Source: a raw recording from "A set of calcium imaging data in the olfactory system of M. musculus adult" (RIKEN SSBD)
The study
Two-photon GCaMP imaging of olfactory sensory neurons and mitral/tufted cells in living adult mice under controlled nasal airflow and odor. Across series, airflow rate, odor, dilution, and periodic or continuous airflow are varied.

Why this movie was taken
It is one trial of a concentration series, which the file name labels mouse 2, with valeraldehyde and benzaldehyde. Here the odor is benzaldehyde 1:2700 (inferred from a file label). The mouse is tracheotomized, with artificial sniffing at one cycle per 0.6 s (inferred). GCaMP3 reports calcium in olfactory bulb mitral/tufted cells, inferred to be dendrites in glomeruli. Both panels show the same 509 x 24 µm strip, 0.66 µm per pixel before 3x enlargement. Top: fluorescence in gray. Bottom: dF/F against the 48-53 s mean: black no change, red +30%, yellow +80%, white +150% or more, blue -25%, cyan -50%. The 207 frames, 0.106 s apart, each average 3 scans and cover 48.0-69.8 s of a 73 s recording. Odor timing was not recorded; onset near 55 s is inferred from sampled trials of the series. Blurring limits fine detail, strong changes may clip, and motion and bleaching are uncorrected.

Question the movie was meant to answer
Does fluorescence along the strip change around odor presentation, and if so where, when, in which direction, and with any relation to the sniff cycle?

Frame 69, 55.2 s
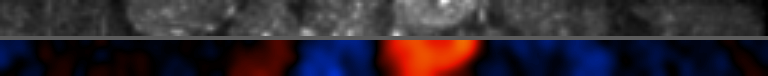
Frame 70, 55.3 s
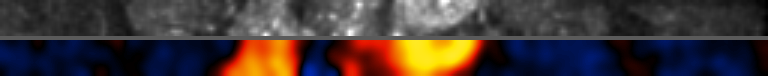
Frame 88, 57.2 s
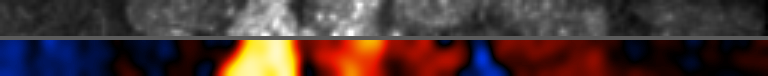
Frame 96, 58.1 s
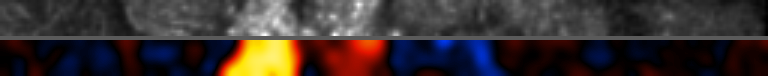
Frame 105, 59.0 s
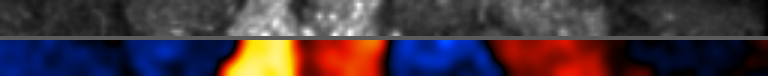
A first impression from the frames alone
The central glomerulus stops responding during probable odor and settles on a flat, lasting floor while its neighbours stay active. Seen: the central signal jumps at 55.2 s, peaks near +105% at 55.7 s and crosses below baseline near 57.7-57.9 s, while the second glomerulus is still near +100%. It then stays between about -15% and -20% to 69.8 s without its former sniff rhythm. The second glomerulus is driven for about 6 s, against under 2 s for the central one, yet its later low is shallower (about -12%). The depth therefore does not scale with the integrated calcium load, and the level is flat rather than recovering. Inference: a tonic, sniff-driven calcium level may be switched off to a floor, by sensory adaptation or depolarization block of the axons, by sustained inhibition, or by lowered mitral/tufted excitability. The short drive with the deeper low also argues against bleaching of bright, calcium-bound GCaMP3.

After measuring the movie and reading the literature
Strong smell response silences a glomerulus's breathing rhythm
In one mouse smell-processing unit (glomerulus), in both of two trials with different odors, a strong, brief odor response was followed by about eight to eleven seconds in which the calcium signal sat below its starting level and no longer followed the artificial sniffs.

The tests that would settle the cause could not be run: there is no blank trial, no reference fluorophore, no image of the sensory axons and only one mouse. What follows separates what is seen from that.

The fall is real. The central glomerulus jumps at 55.2 s, returns to baseline by 57.7 s and then sits about a third below baseline in the gray panel to the end; the colour panel gives about -20%. More telling, its sniff rhythm drops from 15% of baseline to 2% of that amplitude, below off-frequency noise, while six other territories keep 86-176% of theirs in the same frames. Display decoding does not change this, and an added rhythm a quarter as large is recovered.

The second movie repeats it in the same glomerulus with another odor (ratio 0.08). Across both movies, 4 of 4 strongly driven territory-trials, covering three glomeruli, end below baseline with reduced rhythm; 12 of 12 weakly driven ones end between -1% and +42%. The right glomerulus shows both outcomes: rhythm kept under benzaldehyde (1.29), mostly lost under valeraldehyde (0.21).

Several measurements limit the claim. Only the central glomerulus loses the rhythm to below noise. The right one regains 43% of its rhythm by the last window. The second glomerulus had a rhythm only 1.4 times noise before benzaldehyde. Two of 12 weakly driven cases also lose rhythm, with no floor. Drift reached 0.8 um in the second movie.

Floor depth need not follow odor load, because the floor may mostly reveal how much calcium the sniffs had been maintaining. Drop over lost sniff amplitude is 2.3, 2.3 and 2.4 in three cases, but 8.5 in the second glomerulus, and within the central one the drop follows brightness as well as it follows rhythm. The pedestal idea is therefore inference, supported in 3 of 4 cases. The reader's 'active neighbour' is active only during odor.

The cause is untested. Adaptation or silencing of the matching sensory neurons is favoured, since odor and airflow responses share a cAMP pathway; sustained inhibition or reduced mitral/tufted excitability would look the same here. Bleaching, movement and blood absorption explain the selective rhythm loss poorly. Averaging three scans leaves five to six samples per sniff, but the excerpt ends too soon to time recovery.

The nearest paper read shows silencing after bursts in mutant sensory neurons; glomerular habituation and sniff summation are also in print. The source paper could not be opened and may report this. Imaging sensory axons of the same glomeruli for a minute after odor would separate the explanations.

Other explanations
1. Sustained intraglomerular or presynaptic inhibition, or mitral/tufted afterhyperpolarization: about 35%. For: the loss in E is confined to the glomerulus, and far-left and left punctate territories rebound at odor end while driven ones are low. Against: E goes low before that rebound at about 61.5 s, so the rebound is not its cause. Not excluded.
2. Depolarization block of sensory axons, one form of the favoured explanation. For: silencing after a burst in OMP-null neurons. Against: OMP-positive neurons did not silence there, and this mouse's genotype is unknown.
3. Bleaching: under 3%. E has less integrated signal than C and ends lower; E, C and F had rhythm before odor in both trials (C's weakly).
4. Focus or lateral movement: about 5%. Drift reached 0.8 um in the second movie and axial shift was not measured directly. Movement would not remove 92-98% of the rhythm in one glomerulus twice.
5. Blood-volume absorption: under 5% as main cause. It scales the signal, consistent with drop following F0, but would not remove the rhythm. A contribution to depth is not excluded.
6. Loss of nasal airflow: excluded for E, since other territories keep rhythm in the same frames.
7. GCaMP3 nonlinearity at low calcium may exaggerate the rhythm loss; it does not create the fall.
8. Processing. Averaging 3 scans gives 5-6 samples per sniff, too many to erase the rhythm. Gamma, smoothing and colour coding do not change the ratio. The chosen 48-53 s baseline and gray black point set the percentages. The excerpt ends at 69.8 s, so recovery cannot be timed.

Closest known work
Nearest, PMC7198493 (passages read): mechanosensitive olfactory receptor neurons from OMP-null mice burst for 1.7 s after a puff and are then suppressed for 4.7 s; heterozygotes are not. Same: burst, then seconds of silence, with a cAMP-dependent mechanical response. Different: isolated mutant neurons, mechanical trigger, no bulb. Left as new: odor-triggered loss of sniff-locked signal in a mitral/tufted glomerulus in a living mouse.
PMC4585128 (passages read): a 30 s odor reduces later glomerular odor responses for minutes, attributed to sensory-neuron adaptation. Same: glomerular loss after odor. Different: tests odor responses, not sniff-locked baseline activity.
PMC3610170 (passages read): glomerular signals as a temporal sum of sniff responses with habituation. Different: no post-odor floor or rhythm loss in the passages read.
PMC8474650 (passages read): output glomeruli mostly return to baseline after odor (438 of 500); off-activity followed by suppression in 2 of 500. Different: no sniff-rhythm loss in the passages read.
PMC3027679 (passages read): nasal airflow drives respiratory patterning of rat mitral/tufted cells. Different: no post-odor silence in the passages read.
PMC6597857, PMC7335155, PMC3578271 (passages read): nothing matching in the passages read.

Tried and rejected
Floor depth scaling with integrated calcium: rejected (E deeper than C with 2.55 against 9.32). One drop-to-lost-rhythm ratio for all: fails for C (8.5). Rhythm loss lasting 9 s in every strongly driven glomerulus: rejected, F is partly back by 67.4-69.8 s. Weak drive always sparing the rhythm: rejected, C 0.59 and G 0.57 with valeraldehyde. Any odor response silencing the rhythm: rejected, B at +92% kept it. Column rank correlations of early response with late level (-0.76, -0.85): p values not used, because columns are not independent. The same injected-signal test is not interpretable where a rhythm remains, since the two interfere (for example C 0.08). The +150% cut between strong and weak drive was set after seeing the data; no case lies between +65% and +175%. A first registration attempt failed and was redone. One planned search on post-odor afterhyperpolarization could not run, so the print search is incomplete.

